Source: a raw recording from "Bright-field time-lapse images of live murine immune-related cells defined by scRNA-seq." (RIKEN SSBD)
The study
Single live mouse cells were filmed, then isolated by an automated cell picker and profiled by single-cell RNA sequencing, which gave each cell its type. One set covers three cell lines (T cell, leukemia, hematopoietic progenitor), the other primary blood cells (CD4+ T, CD8+ T and B cells). No treatment or control is recorded.

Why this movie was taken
It is one of many recordings in a collection pairing live-cell images with sequencing-defined types; it was not chosen for a particular event. This cell was typed as the leukemia line; the three lines were imaged as a mixture (inferred from the file name). Greyscale bright field, Nikon Ti2-E, 20x objective, one focal plane; brightness is optical contrast and depends on focus, not a reporter. 30 frames, 1 min apart, 0 to 29 min. The field is a 32 x 32 µm crop, enlarged 4x to 0.08 µm per pixel, with fixed contrast and no frames dropped or averaged. The crop appears re-centred on the cell in each frame (inferred), so travel across the dish cannot be read and neighbours or debris may shift. Any other cell in view is of unknown type. Medium, temperature and substrate are unknown.

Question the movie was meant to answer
No specific question is recorded; what do the cell's shape, outline and internal texture look like over 29 min, and do they change?

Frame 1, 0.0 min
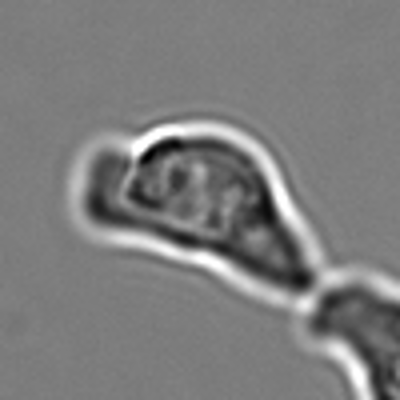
This is a single mouse leukemia-line cell, a blood-lineage cell whose shape is set by a thin actin-myosin cortex under the membrane. In cells of this kind, cortical contraction keeps the body rounded, while local actin growth, or pressure pushing membrane off a weakened cortex, extends a front; contraction gathers the rear into a tapered tail, the uropod. The recording follows that shape and internal texture for 29 min without any known stimulus, to pair appearance with a sequencing-defined identity.

The cell is already polarized rather than resting and round: it is stretched to roughly 20 µm long and 8 µm wide, with a blunt end and a tapered one. At the blunt end it carries a smooth, low-contrast lobe free of granules, set off from the body by a sharp edge, so it is probably a bleb or a thin lamellar protrusion from which organelles are excluded. The granular interior behind it probably holds the nucleus, with chromatin or nucleoli giving the mottling, though bright field cannot separate these from organelles. The tapered end, perhaps a uropod, meets a neighbour of unknown type, by contact or possibly a tether. The intact, well-defined outline gives no sign of death. One frame cannot show which end leads.

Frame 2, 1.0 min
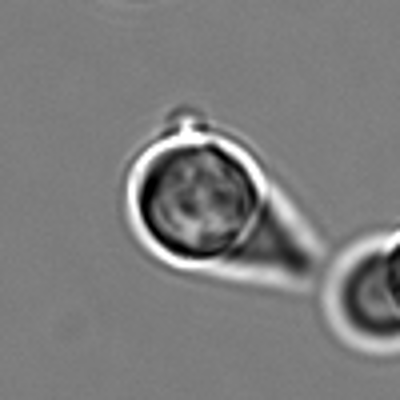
Within one minute the cell draws its rear in and rounds up, so the elongated shape was not a stable one. Against the stationary background, the outer edge of the blunt lobe stays in place to within about 1 µm, while the granular body moves some 4–5 µm into it and the tapered tip follows by about 5 µm. The lobe was therefore filled from behind, not pulled back, which makes the blunt end the probable front. The body is now nearly circular, about 9 µm across, probably because the actin-myosin cortex contracts around it and gathers nucleus and organelles into a compact ball.

The side facing the neighbour is now a smooth, granule-free wedge about 5 µm long, set off from the body by a sharp edge much as the first lobe was. Contents probably left the tapered end as the body moved forward, although cytoplasm pushed into a new protrusion is not excluded. A free bleb would be round, so the pointed shape fits a stretched rear, but its tip has slid along with the cell and so is not firmly fixed to the dish. A small knob on the upper flank is probably a new bleb or an adhering particle. The one-minute gap hides the intermediate steps.

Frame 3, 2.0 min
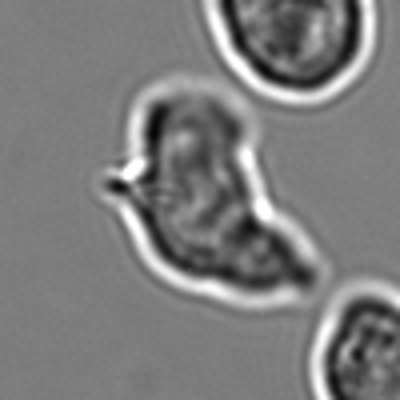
The cell re-extends within a minute, so the rounding was a brief contraction and the cell is cycling between compact and stretched shapes. It is again roughly 18 µm long, with a broad, blunt lobe that reaches about 10 µm beyond the earlier rounded outline and points in a somewhat different direction from the first lobe. The new lobe's faint, soft edge suggests a thin margin, probably a new front built by actin growth or by cytoplasm pushed into weakened cortex.

The sharp border at the base of the wedge is gone and mottled contents now reach almost to its tip. The wedge was therefore continuous with the cell, and organelles have flowed or been squeezed into it. Indentations on both flanks probably mark local cortical contraction or the base of the new lobe. A short spike at one of them may be the earlier knob; it has moved well over 5 µm across the dish, so it is not a fibre anchored there.

The tip stays pointed although it has advanced about 6 µm over the dish and the neighbour has shifted relative to it. Neither a tether nor firm substrate attachment is needed to explain it, and a uropod drawn along behind the cell is more plausible.

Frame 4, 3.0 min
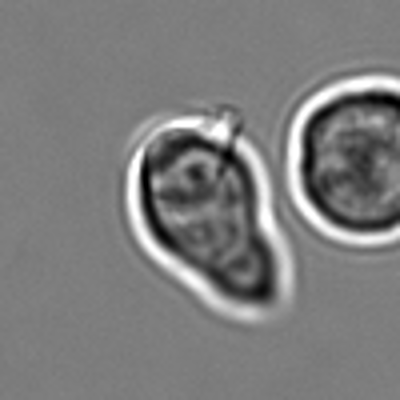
The cell shortens from about 18 to 15 µm, excluding the halo, and smooths into a pear shape because its rear catches up with its front. Against the stationary background the blunt edge still advances about 5 µm, while the tail tip advances about 7 µm. Contraction is therefore mainly at the rear, and front-back polarity survives. The broad lobe has been filled by advancing body contents, and the flank notches have largely relaxed. The narrow tip is now a blunt, thicker tail, as expected if a uropod had shortened or let go. That tail no longer points at a neighbour, so it does not need contact there to persist.

A small, clearer cap outside a dark arc at the blunt end may be a new bleb. The cell as a whole has moved roughly 8 µm blunt end first, passing the round neighbour, which favours the taper as the rear.

The knob now sits near the blunt end. If it is the same structure, it is carried on the cell, so a dish-anchored retraction fibre is less likely than a surface projection or adhering particle. The ringed dark spot inside could be a nucleolus or vesicle.

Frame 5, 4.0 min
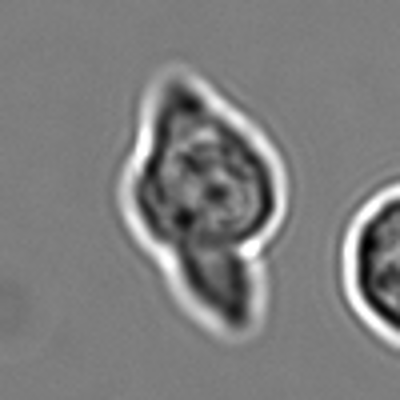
The cell stretches again, from about 15 to 20 µm, and now separates into a compact granular body and a distinct tail. A sharp notch marks a neck between them, where a ring of cortex is probably contracting. Behind it, the tail, which held mottled contents a minute ago, is smooth and granule-free for about 7 µm. This repeats the clear wedge seen at 1 min and favours contents withdrawing forward over fresh cytoplasm being pushed in. The curved border at the neck could be the rear of the nucleus, with the dark spots as nucleoli or organelles.

The opposite end has changed from a rounded cap into a narrow protrusion, probably driven by actin growth or squeezed-out cytoplasm. The neighbour has fallen back toward the tail side by roughly 8–10 µm, so if it is stationary, the cell is travelling with this end in front, strengthening the uropod reading. The surface knob is no longer visible; it may have been resorbed, shed or moved out of focus.

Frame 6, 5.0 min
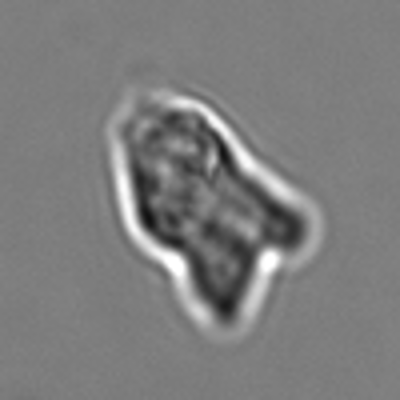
The cell remodels both ends within a minute while staying about 18–20 µm long, so protrusion and contraction are running together: front and tail tip each advance about 10 µm over the dish. Its narrow front has become a broad, blunt end with a faint outer edge, probably a thin margin where actin growth or pressure is spreading the front sideways. A rounded lobe about 4 µm long now juts from the rear flank, just ahead of the notch at the neck. It reaches about 4 µm outside the cell's previous outline, so it is a new side protrusion, perhaps a bleb, and not a corner of the body left behind.

The notches remain almost as far apart as before, but the curved border between them is gone and mottled texture extends toward the tail. The clear tail therefore depended more on where the nucleus and organelles sat than on a tight contractile ring. The tail persists, shorter and more pointed, and follows the direction of travel, which supports a uropod.

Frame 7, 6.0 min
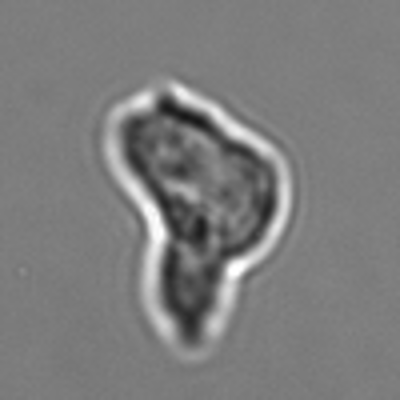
The cell takes its side lobe back into the body and re-forms a distinct tail, so it is redistributing its volume while staying about 20 µm long. The lobe no longer juts out; the flank has become one broad, rounded shoulder with finely mottled contents up to its margin. Cortical tension probably drew the tip in while cytoplasm, and possibly the nucleus, moved in behind it, as when a bleb or side protrusion is absorbed.

The tail has lengthened from roughly 5 to 7 µm behind a somewhat narrower neck, and the opposite flank is now concave. Its tip advances less than 3 µm over the dish while the cell as a whole moves about 5 µm, so the tail lengthens partly because it lags. Brief holding on the substrate would explain this, though local contraction could also shape it. Faint texture remains in the tail, so narrowing does not exclude all contents. The dark spot just ahead of the neck may be a vesicle or crowded organelles.

The front loses its faint margin and becomes angular with a small point, suggesting that its thin protrusion has retracted or thickened.

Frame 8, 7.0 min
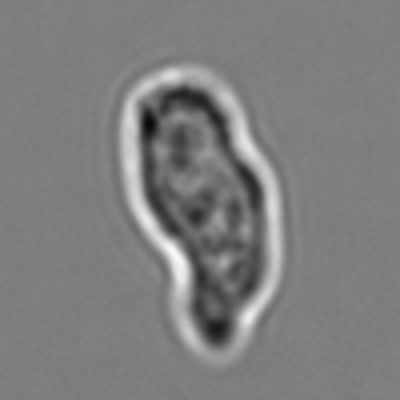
The cell makes a long stride, moving about 13 µm in one minute with front and tail tip advancing together, so its length changes little (about 20 to 21 µm). As it does so, its broad body narrows to a more even, elongated cylinder. The rear shoulder has flattened, and the widest part has shrunk from roughly 12 to 8–9 µm. Cortical tension along the flanks and rear probably squeezes cytoplasm forward, though the body could also have rotated or changed height out of view.

Mottled contents now fill what was the upper tail, leaving a blunt stub of about 3–4 µm. The tail therefore shortens mainly because the body widens into its base. The flank notches no longer lie level, the former shoulder's notch being nearer the tip, which further weakens the idea of a fixed contractile ring.

At the front, the angular point has given way to a smooth rounded cap, as expected if pressure or actin growth pushed it outward. A dark spot at its corner may be that point displaced sideways, or the earlier knob. A shallow indentation behind the cap probably marks its base.

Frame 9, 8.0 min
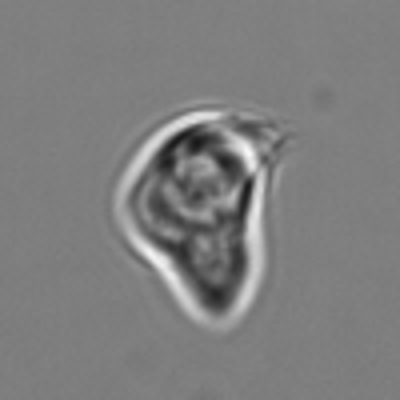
The cell shortens again, from about 21 to 15–16 µm, while its body bulges to roughly 10 µm wide, and it puts out a thin, wrinkled sheet at one corner of the front. The shortening comes from the rear: the tail tip is drawn forward about 12–13 µm in the minute, while the front edge still advances about 7 µm. Unlike the earlier rounded caps, the sheet reaches 3–4 µm past the sharp edge of the thick body and carries fine ribs, so pressure alone is a poor explanation. It is probably a flat, actin-rich ruffle or lamella with organelles excluded. It lies several micrometres ahead of where the rounded cap's edge had been, so it is not membrane left behind by a withdrawing cap, although membrane folding may add to the ribs.

Contraction is again partial: the rear keeps its taper, but the stub and neck have merged into a broad cone holding mottled contents, consistent with a uropod being drawn into the body. Cytoplasm has been pushed sideways into an angular shoulder. A rounded structure about 5 µm across, with a dark spot inside, now stands out in the body; it may be the nucleus with a nucleolus, or organelles crowded by shortening.

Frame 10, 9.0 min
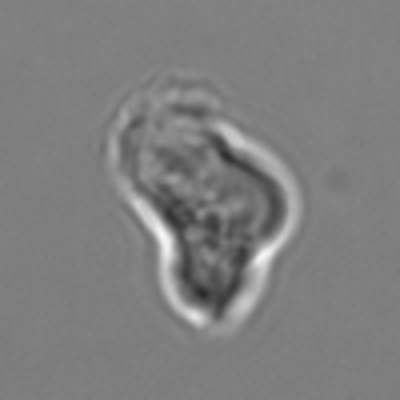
The cell re-extends from about 15–16 to 20–21 µm by spreading a broad, thin front, so the last contraction was again brief. The wrinkled corner sheet is gone from its former site, and a wider, faintly ribbed margin now covers the opposite corner and tip. Its low edge contrast suggests flattened cytoplasm, probably spread by actin growth. This favours an active ruffle or lamella over leftover membrane, although one minute cannot show whether the first sheet slid across or was replaced.

Behind the front, one flank straightens and then pinches in, while the other bulges into a smooth shoulder. Notches on both sides re-form a neck and a tail about 6 µm long, still with granular contents. Cortical tension is probably redistributing cytoplasm between these regions. The rounded internal structure no longer stands out; it may have flattened or shifted, or been crowded organelles.

A particle beside the cell falls back tailward by about 7 µm. If it is fixed to the dish, the broad end is leading, which supports the taper as the rear.

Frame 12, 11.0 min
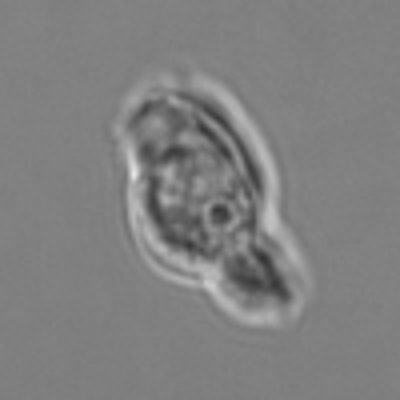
The cell keeps its front-back polarity and travels fast while bending: after a step of about 6 µm it covers about 16 µm in the next minute, tail included, with its length near 20 µm. First the ribbed front sheet disappears and the tail sharpens into a finger about 5 µm wide. A minute later the shoulder on one flank has flattened and the opposite flank bulges, while the tail has swung so that the body-tail bend reverses. Cortical tension probably shifts between the flanks, though whole-cell rotation may contribute. A neck survives this turn, so it behaves as a regional constriction at the tail base, though a rigid nucleus just ahead could help define it.

At the front, a rounded lobe about 4–5 µm across now lies ahead of a dark arc, probably cytoplasm pushed forward or a thickened remnant of the old sheet. The particle beside the cell falls back another 6–7 µm before leaving view, as expected for front-first travel over the dish.

A ringed dark spot becomes distinct just ahead of the neck. It may be a vesicle, droplet or nucleolus; the softer outlines and clear flank strips suggest that changed height or focus contributes to its visibility.

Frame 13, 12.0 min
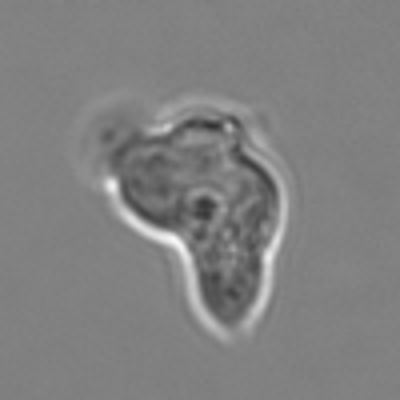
The cell shortens from about 20 to 16–17 µm and spreads its front half sideways to roughly 13–14 µm, turning a bent body into a broad front with a narrow tail. The front now carries two bulges, a rounded side lobe and a shallow cap with a dark rim. Two regions of actin growth or pressure-driven expansion may be competing there, as in other amoeboid cells before a turn, but no new direction is established. A blurred, low-contrast patch beyond the side lobe may be a protrusion raised out of focus, or a nearby particle.

At the rear, the tail swings again and persists, about 5–6 µm wide, with mottled contents almost to its tip. The notches are now wide apart and offset, so the neck looks more like a broad-body-to-tail transition than a tight constriction. Its survival through another front reshaping strengthens the uropod reading.

The ringed spot stays in the central body, 3–4 µm ahead of the neck, and looks larger and divided. It may be two adjacent vesicles or nucleoli, although sharper outlines indicate that focus has changed too.

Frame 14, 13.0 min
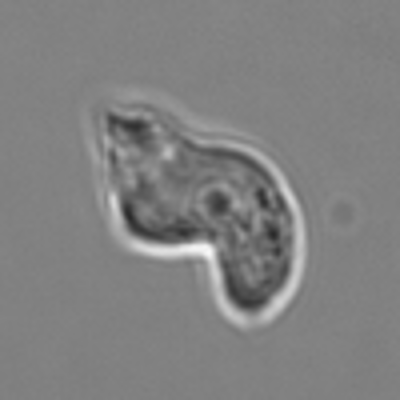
The cell resolves the competition at its front by turning. The side lobe becomes the new leading end, and the body now bends by roughly a right angle between front and tail while still travelling about 9 µm in the minute. The central cap is not simply pulled back: the body advances past its site, which now lies along the outer flank. The new front ends in a straight, faintly ribbed margin with an angular corner, probably a thin actin-rich sheet like those at 8 and 9 min. It faces the same way as the blurred patch, which suits a raised protrusion there, but the cell has since advanced over the patch's position, so a particle is not excluded.

One flank folds into a sharp notch while the other stretches into a smooth curve and loses its notch. The neck is therefore now a one-sided hinge, probably shaped by uneven cortical tension, not a contractile ring. The tail stays granular but becomes shorter and blunter, as expected if a uropod is partly drawn in. Dark granules, probably vesicles, lie along the outer curve.

The ringed spot is single again, so its apparent division was probably a focus or orientation effect; it remains near the bend, and may be a vesicle or nucleolus.

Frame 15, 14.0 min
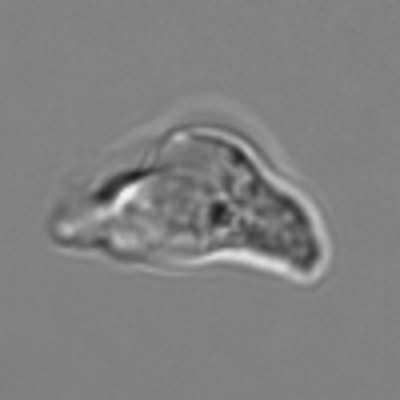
The cell carries its turn through to the rear by straightening: it travels about 12 µm, the tail swings roughly into line behind the new front, and the deep notch opens into a shallow concavity. End-to-end length stays near 21 µm. Because the hinge disappears once the ends align, it was probably a passing product of bending and uneven cortical tension.

The leading end extends as a narrow, pale projection about 4–5 µm long, probably built by actin growth or squeezed-out cytoplasm. A paired dark-bright edge behind its upper margin suggests a steep fold or raised sheet, although focus affects this contrast. Fine lines connect that fold to a smooth, nearly granule-free shoulder, which may be a ruffle, bleb or remnant of the previous front.

Contents are now clearly sorted, with a pale front half and dark granules concentrated rearward into the sharpened tail. In motile leukocytes lysosomes gather in the uropod and promote myosin contraction there (PMC8184920), so some of these granules may be such organelles. The central spot lies at this boundary but is darker, angular and less ringed, probably from changed focus or deformation; its identity remains open.

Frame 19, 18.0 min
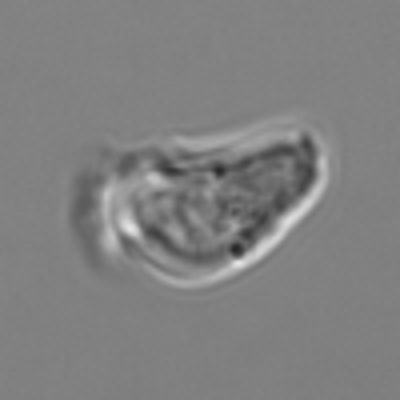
The cell curves onward in a wide turn and then slows: over these minutes it travels about 8, then 13, then only 3–4 µm, rebuilding its front while keeping its tail behind. The narrow projection was another short-lived protrusion. By 15 min the body is a compact oval ahead of a sharp neck. It then broadens, and by 17 min it folds at a deep one-sided notch, shortening from about 21 to 17–18 µm during the longest stride, in which the tail is hauled about 14 µm. A minute later the notch opens and the tail merges into a wide cone, further evidence that the hinge comes and goes with bending, probably through uneven cortical tension.

The sideways bulge at 17 min points along the curve but is not kept as the front. A faint ruffle on the adjacent margin is followed by a broad, blurred rim there, probably an actin-rich sheet raised out of focus.

At 15 min a rounded, pale structure 6–7 µm across, perhaps the nucleus, lies ahead of the dark spot. A similar spot later abuts the flank. If it is the same one, a mobile vesicle or droplet is likelier than a nucleolus, though a second granule confuses tracking. Mottling again fills most of the body, so the front-rear sorting was temporary.

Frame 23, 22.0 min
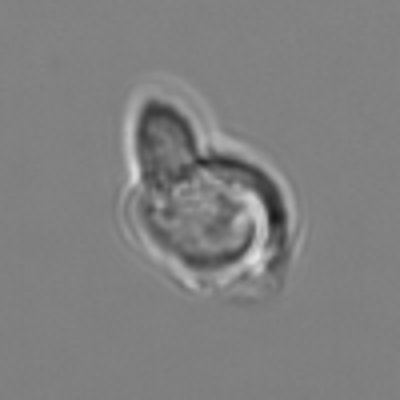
The cell stalls and then turns about its tail. At 18–19 min it moves only about 1 µm and the blurred rim becomes a folded, pointed sheet. By 20 min it has shortened to about 15 µm and its axis has swung by roughly 75°, with a broad, flat front facing a new direction; by 22 min the swing is about 100°. The tail tip shifts only about 2 µm during the first swing and less than 1 µm per minute after it, so the body and front pivot around a nearly fixed rear, which strengthens the uropod reading and suggests adhesion there. Abandoning the old front and steering a new one explains this better than whole-cell rotation, although flow swinging a tethered cell is not fully excluded.

The cell re-extends to about 19–20 µm and spreads a thin, granule-free sheet, probably actin-rich, from one front corner. By 22 min this has become a steep crescent along the flank with a ruffled end, perhaps the sheet lifting, folding or drawing back, and the cell again makes almost no headway.

Contents refill the tail at 21 min, then mostly leave it a smooth finger about 6 µm long, so the sorting is repeatedly reversible. At 19 min granules crowd between the tail and a rounded, pale region, as expected if the nucleus lies ahead of the organelles. The ringed spot's track remains uncertain.

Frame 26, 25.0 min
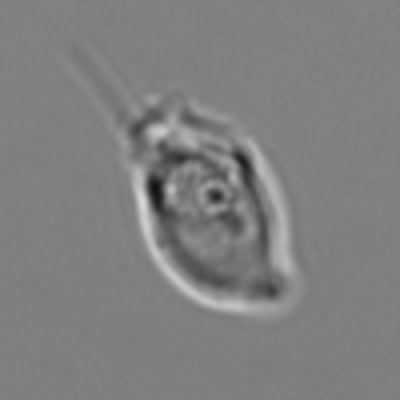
The cell completes another stretch-contract cycle while creeping forward at 4–6 µm per minute along its new direction, and then loses its distinct tail. It extends to about 23 µm with a broad, ruffled front, then shortens to about 16 µm as the front becomes a thick, granule-free dome ahead of a sharp fold. The dome is probably cytoplasm pushed into a bleb, or a sheet folded back by contraction. The tail tip, nearly fixed before, now comes forward too, by about 3, 7 and 5 µm in successive minutes.

A faint line first appears at the tail tip. By 25 min a straight, thin process at least 8 µm long extends from that end, while the tail has collapsed into folded membrane. The process lies on the line seen a minute earlier, and its outer part has stayed in place on the dish while the cell moved almost 5 µm away. It is therefore probably a retraction fibre or drawn-out membrane left where the uropod stuck. The opposite end is now smooth and pointed and still leads, so loss of the tail shape has not yet changed the direction of travel.

The ringed spot appears near the flank, then centrally. If it is one structure, a mobile vesicle or droplet remains likelier than a nucleolus, although body rotation could also shift it.

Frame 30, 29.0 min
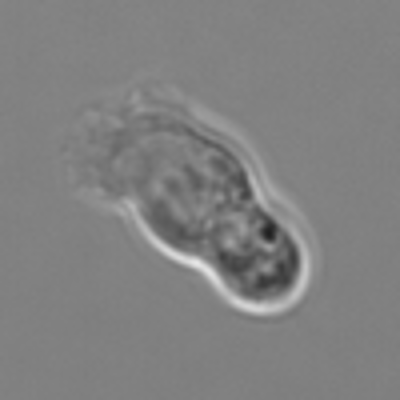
The cell reverses its polarity: it builds a new front where the collapsed tail had been and then travels that way. After moving less than 3 µm from 25 to 26 min, it shows a thicker protrusion close to the thin process, which is no longer distinct, and a second, pale one beside it. By 27 min a granular lobe about 11 µm long covers the track along which the old rear had withdrawn, while the main body has barely moved. The body then follows, covering roughly 10 µm per minute back along its earlier path. The lobe grows out of the old rear while the body stays put, so reversal fits better than rotation of the whole cell. Actin growth probably starts the protrusion, and contraction of the body, now rounded behind a narrow neck, could squeeze cytoplasm into it. In neutrophil-like cells made to reverse, the old rear likewise starts to lead before the old front shuts down, and a rear strong in myosin resists this (PMC8595366).

The neck resembles a division furrow, but it reopens as the lobe flattens into a sheet, so division is unlikely. By 29 min the cell is about 22 µm long, with a broad, ruffled front and a rounded, granule-packed rear behind a new waist, consistent with a rebuilt uropod. A dark spot now lies in that rear; if it is the tracked one, a vesicle remains likelier than a nucleolus.

The recording ends with the cell still actively reshaping and no sign of death.

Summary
This leukemia-line cell crawls as a fast amoeboid cell. Its shape probably reflects a balance between actin growth or pressure, which extends the front, and actin-myosin contraction, which brings up and gathers the rear.

It began polarized at 0 min, rounded to about 9 µm across at 1 min as the rear came in behind a stationary front edge, and re-extended by 2 min. Over the next minutes it cycled between about 15 and 21 µm. The front was repeatedly rebuilt as smooth lobes, narrow projections or thin ribbed sheets (8–9 min), while a probable uropod shortened and re-formed. Although each frame is re-centred, faint stationary background lets travel be followed, assuming the stage itself held still. The cell moved blunt end first at about 9 µm per minute on average for 18 min, with strides of 13–16 µm and a net shift of about 120 µm.

A side lobe became the new front in the 12–14 min turn, and the path went on curving until the cell stalled at 18–19 min. Its axis then swung by about 100° by 22 min around a nearly fixed tail tip, and it crept off in the new direction at about 4 µm per minute. At 25 min the tail collapsed, leaving a thin process in place on the dish. A new front then grew from that end, and by 27–29 min the cell was travelling back along its path at about 8–10 µm per minute, with a broad ruffled front and a granule-packed rear.

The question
The movie answers the descriptive question clearly: the cell changes shape, outline and texture throughout, often within a minute. It alternates between compact (1 min), tapered or necked (0, 4, 9 min), bent (13 min) and elongated (14, 29 min) forms. Its outline ranges from smooth lobes to ruffled margins. Its mottled interior repeatedly enters and leaves the tail, with granules concentrated rearward at 14 and 29 min. Most shortening occurs as the rear catches up with an advancing front, so the shape cycle is largely a crawling cycle.

The causes are answered only partly. One-minute gaps, a single focal plane and no actin, myosin or nuclear marker leave forces and organelles inferred. One cell also cannot show whether this behaviour distinguishes the leukemia line; another cell of the line in the same collection stayed polarized and ruffled but moved only about 1 µm per minute.

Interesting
1. The probable uropod outlasts many fronts and serves as a pivot, then collapses before polarity reverses (25–29 min). The cell had already slowed to less than half its earlier speed. In neutrophil-like cells, slow and weakly polarized cells reverse more readily and rear myosin opposes reversal (PMC8595366). Confidence is high that travel reversed and moderate that rear weakening allowed it. Actin and myosin reporters, at intervals of a few seconds, would test this.

2. Granules repeatedly sort behind a paler region, then remix, and a dark spot is seen near the middle at 14 min and in the rear at 29 min. Cytoplasmic flow or microtubule transport could move them around the nucleus; in motile leukocytes lysosomes gather in the uropod (PMC8184920). Sorting is fairly certain; the spot's identity and continuity are not. Nuclear, lysosomal and lipid dyes, with microtubule disruption, would help.

3. Broad, low-contrast ruffled fronts are more prominent at 9 and 29 min than at 0 or 4 min, when lobes and projections had smoother edges. The cell may switch between pressure-driven and actin-sheet protrusion, or vary its adhesion. Confidence is low, since height and focus alter contrast. Three-dimensional actin-membrane imaging, adhesion imaging and Arp2/3 or myosin inhibition would separate these.

